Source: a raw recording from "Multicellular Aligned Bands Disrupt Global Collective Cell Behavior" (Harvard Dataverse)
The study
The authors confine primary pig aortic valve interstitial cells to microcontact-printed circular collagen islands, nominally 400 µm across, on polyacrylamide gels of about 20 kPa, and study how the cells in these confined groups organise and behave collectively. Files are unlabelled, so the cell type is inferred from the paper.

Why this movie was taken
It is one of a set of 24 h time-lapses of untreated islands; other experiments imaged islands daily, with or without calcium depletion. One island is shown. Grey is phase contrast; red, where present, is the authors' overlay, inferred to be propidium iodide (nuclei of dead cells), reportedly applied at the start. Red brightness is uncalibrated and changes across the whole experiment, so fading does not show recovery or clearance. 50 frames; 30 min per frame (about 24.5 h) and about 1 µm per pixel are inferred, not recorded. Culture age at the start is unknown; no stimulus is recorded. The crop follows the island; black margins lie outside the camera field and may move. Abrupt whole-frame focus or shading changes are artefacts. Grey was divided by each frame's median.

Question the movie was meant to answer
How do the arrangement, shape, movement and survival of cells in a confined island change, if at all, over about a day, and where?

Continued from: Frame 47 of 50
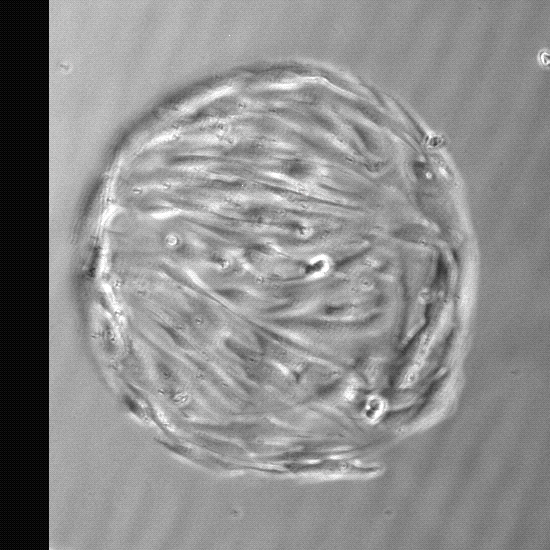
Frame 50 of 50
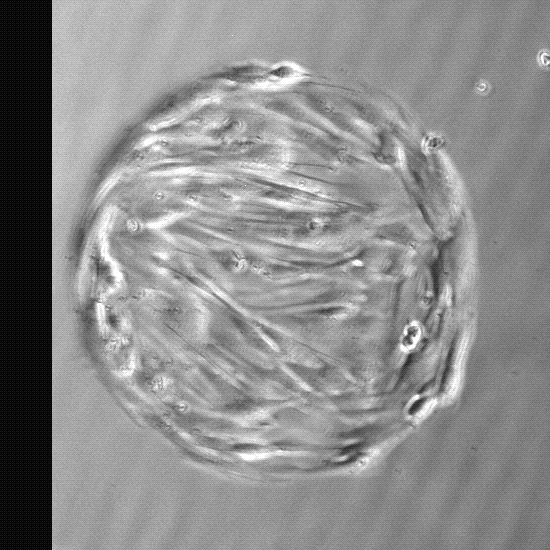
Cells are still dividing as the movie ends, and the confined sheet keeps its order around them. On the border of the oblique domain, a spindle thickens, gathers into an elongated lobed body, then thins back into the line of its neighbours, all within about 90 minutes. This fits division along the local alignment, though no daughters are resolved. A left-rim cell stands up, becomes a blebbed two-lobed cluster, then loses height. The central lobed cell respreads within a step, as does the uneven lower-right cell, but without a resolved pair.

Three cells are now raised: a tapered one on the upper rim, an oval on the lower-right rim, and a lobed body inside the right rim, where a beaded spindle lay one step earlier. Their fates fall outside the movie. The unspread left-interior body drifts toward the rim, probably carried.

Over the day, the circumferential edge and diverging interior domains persist. In the second half, the outer belt streamed anticlockwise by roughly 5–9 µm per hour, taking size and frame interval as inferred, while the interior did not turn with it. No new dye-marked nucleus appeared on the island, but the weak stain leaves survival uncertain.

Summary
Valve interstitial cells grip the collagen disc and one another but not the surrounding gel, so they form a sheet with a fixed edge. Rim cells follow that edge, while interior cells form horizontal and oblique domains that diverge from the left. Other confined contractile cells align this way through crowding, adhesion and actomyosin tension, none measured here.

The sheet was confluent at the start, with about eight dye-marked nuclei. Over the first 6 h, neighbours probably jostled some of these nuclei while alignment shifted, and a rounded cell spread along the upper-right margin. Throughout, cells rounded up, often became two-lobed and respread, usually within 30–90 minutes, which is best explained by mitosis. By about 9.5 h the domains were distinct. At 12.5 h loose bodies vanished during an abrupt field and focus shift. From about then to the end, the outer belt streamed anticlockwise, roughly 5–9 µm per hour on the inferred scale. Meanwhile the upper-left rim emptied and refilled (about 13.5–17 h), a right-rim cell divided slowly (13.5–16 h), several neighbours rounded at the lower right (17.5–19 h), and a left-rim wedge formed by 18 h and broke by 20.5 h. At 24.5 h both domains and a roughly circular margin remained, with three cells still raised.

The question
The movie answers this partly. Arrangement is clearest: rim cells stay circumferential and interior domains diverge from the left (frames 12, 26, 36, 50). Early blur and the frame-26 refocus prevent comparison across that step, but afterwards the upper domain became more parallel (orientation order about 0.75 to 0.92, where 1 is perfect), while the oblique one changed little. Shape changes are well shown: cells round and respread at the rim and inside, most convincingly as division in frames 20–25, 33–36 and 45–47. Movement was local and without net rotation at first (frames 1–17); later the rim circulated while the interior did not turn with it (frames 26–50). Individual cells were not tracked. Survival is largely unanswered. Dye marks scattered deaths before frame 1, and the only later mark was on a loose body outside. The signal was blank in frames 21–25 on every island examined. Its faint return near old sites suggests that some dead nuclei stayed in the sheet, but it is too weak to exclude new deaths.

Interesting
First, the rim turned from aligned to circulating. Three sister islands measured the same way showed no comparably consistent drift, so this is not simply imaging. Some cultured cells on patterns have a built-in handedness (PMC12677580), but one island cannot separate that from chance or from the disturbance near 12.5 h. I am confident of the movement, not its cause. Tracking labelled nuclei on many islands, with and without myosin inhibition, would test it.

Second, the sheet keeps its outline and order despite repeated apparent divisions. Daughters may overlap, compact or replace lost cells. I am fairly sure of frequent division, but not of a net increase. Several cells also rounded together where horizontal cells meet the right rim (frames 36–39), a zone resembling an orientational defect; stress might favour cycling there, or it was chance. Cell counts, traction maps and a cell-cycle reporter would tell.

Third, rim pairs often lay along the edge, whereas interior pairs were mixed, and one right-rim cell bulging past the collagen took unusually long, with heavy blebbing (frames 28–33). Edge adhesion might orient division, and weak adhesion might delay it. My confidence is low, given few cells and 30-minute sampling. Imaging labelled chromosomes and adhesions every few minutes would test both.

